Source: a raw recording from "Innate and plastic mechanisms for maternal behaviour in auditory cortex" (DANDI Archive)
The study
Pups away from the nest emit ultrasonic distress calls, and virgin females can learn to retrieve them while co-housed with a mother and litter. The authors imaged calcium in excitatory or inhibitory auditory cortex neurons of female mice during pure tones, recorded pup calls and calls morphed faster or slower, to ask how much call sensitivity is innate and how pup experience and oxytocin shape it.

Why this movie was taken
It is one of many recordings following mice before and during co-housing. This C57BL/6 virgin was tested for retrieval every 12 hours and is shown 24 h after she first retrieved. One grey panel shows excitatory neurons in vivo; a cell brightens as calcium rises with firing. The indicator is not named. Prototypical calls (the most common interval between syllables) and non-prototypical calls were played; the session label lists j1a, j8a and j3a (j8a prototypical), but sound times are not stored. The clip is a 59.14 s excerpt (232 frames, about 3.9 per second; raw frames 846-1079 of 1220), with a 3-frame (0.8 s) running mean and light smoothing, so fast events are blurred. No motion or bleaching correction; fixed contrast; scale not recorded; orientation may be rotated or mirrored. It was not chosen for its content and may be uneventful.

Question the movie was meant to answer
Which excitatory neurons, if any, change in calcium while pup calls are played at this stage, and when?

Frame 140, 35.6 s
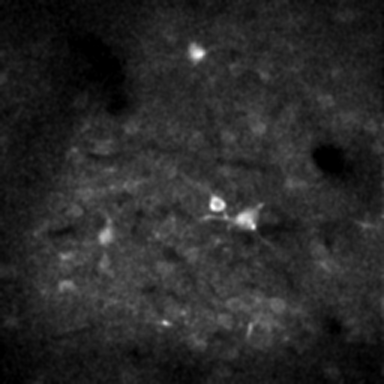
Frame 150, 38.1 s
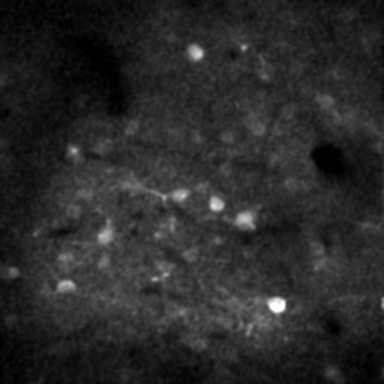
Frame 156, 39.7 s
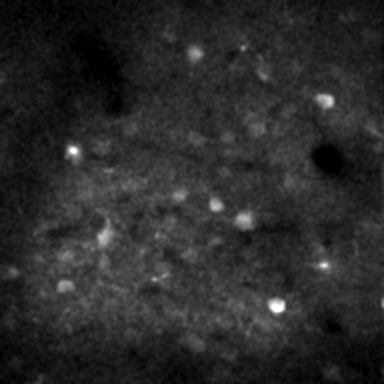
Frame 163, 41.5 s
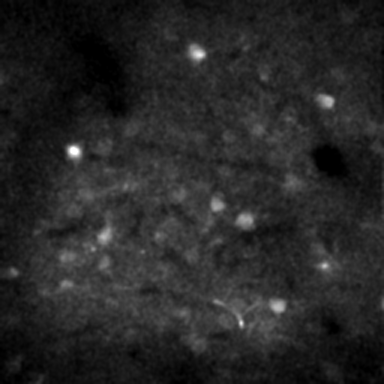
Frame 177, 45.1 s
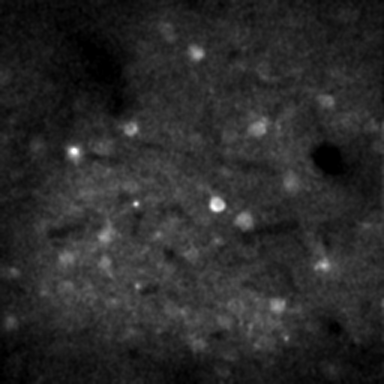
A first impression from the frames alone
Somata turn from ring to filled disc: the nuclear signal may lag the cytoplasm. The upper bright soma is a sharp ring with a dark centre at 35.3-35.6 s, but by 37.1-38.1 s it is dimmer and its centre is filled. The soma below the elongated vessel is a bright ring at 43.8 s and shows little central hole by 47.1 s. At 50.7 s it again has a paler interior, and at 52.2-54.0 s it is a more even disc. The notes used dark centres only as a sign of nuclear exclusion. A centre that fills as the rim falls suggests calcium reaching some indicator in the nucleus later and clearing more slowly. Nuclear calcium is known to link activity to transcription, which would matter during retrieval learning, but nuclear indicator is also a known sign of high expression. That would distort the kinetics, including these cells' long bright periods.

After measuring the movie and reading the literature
Cell centres fade more slowly than their rims
When most of the measured brain cells become active, the middle of the cell body, probably the nucleus, fades more slowly than the rim, and because the same happens in other mice and while pure tones are played, nothing ties it to pup calls.

Two excitatory neurons in this field light up as rings with a dark middle and end as filled discs. The pixels bear this out in 4 of 4 events. In the upper neuron the centre is below the rim at frames 139-140 and above it by 145-159; the rim half-decays in 2.0 s, the centre in 3.8 s. The neuron below the vessel repeats this three times, more weakly, and in its first event the two half-decays are equal.

There was no nuclear marker and no unsmoothed raw data, so the tests that would settle a nuclear origin could not be run. What can be tested is whether the centre is a scaled copy of the rim. It is not. At equal rim brightness the centre is 1.1 to 1.75 times brighter while the cell fades than while it lights up. A static cubic curve leaves more than twice the error of a model mixing an immediate and a smoothed copy of the rim, time constant about 2 s. The running mean acts equally on both regions and should not create this; display clipping spoils some peaks and the upper cell after about 45 s, but unclipped events show the effect.

The first reader named a focus shift as the refuting test. One surround measure did dip at the ring frames, but quiet tissue, without the active neighbour, is ordinary at ring and disc frames alike.

Across six movies (this one and five others) from four mice, 45 of 54 cells and 71 of 87 events show the lag. Swapping centre and rim reverses the sign, and halves of the rim show nothing. Against it, 16 events and 9 cells do not, and mouse EV38 gives only 9 of 14 cells. On average the centre half-falls 0.38 s later, but half-rises only 0.03 s later, too little to read at 3.9 frames per second. So the finding is slower fading, not late arrival. Nor is it confined to ringed cells: 27 of 31 events with a dim centre, but also 44 of 56 without, show it (tally of).

The likeliest cause, about 75%, is indicator in the nucleus, where the signal clears later, mixed with out-of-focus cytoplasm. Slow cytoplasm or stores near the nucleus remain possible. Since tone movies show it too, nothing links it to pup calls or retrieval.

The record does not mention it; the paper could not be opened. Nucleus-filled GCaMP neurons in cortex are known to be slow, whereas Eder and Bading found no measurable delay in cultured cells. What is left is a within-cell example of a known kind, useful as a caution: whole-soma traces here blend two time courses.

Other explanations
1. Focus shift from mid-soma to cap (4%). Quiet surrounding pixels match the median equally at ring and disc frames (0.88 at 139, 0.88 at 147; mean 0.853, SD 0.027), and ring-vs-disc epoch correlation 0.846 is inside the controls 0.815-0.863. Against that, the first surround test dipped at 139-141 (0.80-0.81); its mask probably still held the active neighbour, as the dip vanishes when this is removed. Small focus changes in other cells were not tested.
2. Clipping, gamma or a static nonlinear response (3%). Clipping does fill some peak frames, but the effect survives gamma inversion and dropping clipped events, and a static curve fits worse by more than twofold.
3. Slow cytoplasm or stores near the nucleus, or shell-to-core delay, with no nuclear signal (12%). Not separable at this resolution; the lag in non-ringed cells leaves room for it.
4. Neuropil or neighbouring-process light adding a faster component to the rim (6%). Surround was subtracted and half-rim controls are null, but these would miss a symmetric surround signal; other surround corrections and rim widths were not tried systematically.
5. Running mean, smoothing or scan timing: a symmetric average applied equally cannot create hysteresis from proportional traces (reasoning, not simulated).

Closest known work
Nearest opened: PMC9699699 (GCaMP-X, eLife 2022; passages read). Same: in vivo two-photon of cortical neurons with indicator in the nucleus, where nucleus-filled cells have wider transients and slower on/off rates. Differs: in the passages read it compares cells, not rim and centre in one event. Left as new: only the within-cell comparison in this dataset.
PMC1950097 (Eder & Bading 2007; passages read). Same: nuclear and cytosolic signals in one neuron. Differs: cultured hippocampal cells, Fluo-4, uncaging; virtually identical kinetics and no measurable delay, which agrees with our near-simultaneous rise but not with the slower fading.
PMC3465963 (passages read): GCaMP3 absent from most nuclei, R-GECO1 enters; no compartment kinetics there.
PMC2718706 (passages read): nuclear calcium and transcription; no compartment lag there.
PMC12040222 (passages read): nuclear filling as a known concern; no compartment lag there.
Recalled, not openable, leads only: GCaMP3/GCaMP6 reports on nucleus-filled cells and a nuclear GCaMP study in CA1 (searches and failed reads).

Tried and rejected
Focus shift in the named cells (after an ambiguous mask); clipping as the whole cause; static nonlinear scaling; within-rim differences (null); reference-noise bias (swapping reverses the sign). Specificity to pup-call playback rejected, since two tone movies show it (5/5 and 9/14 cells). A delayed rise is not established. First registration attempt crashed.

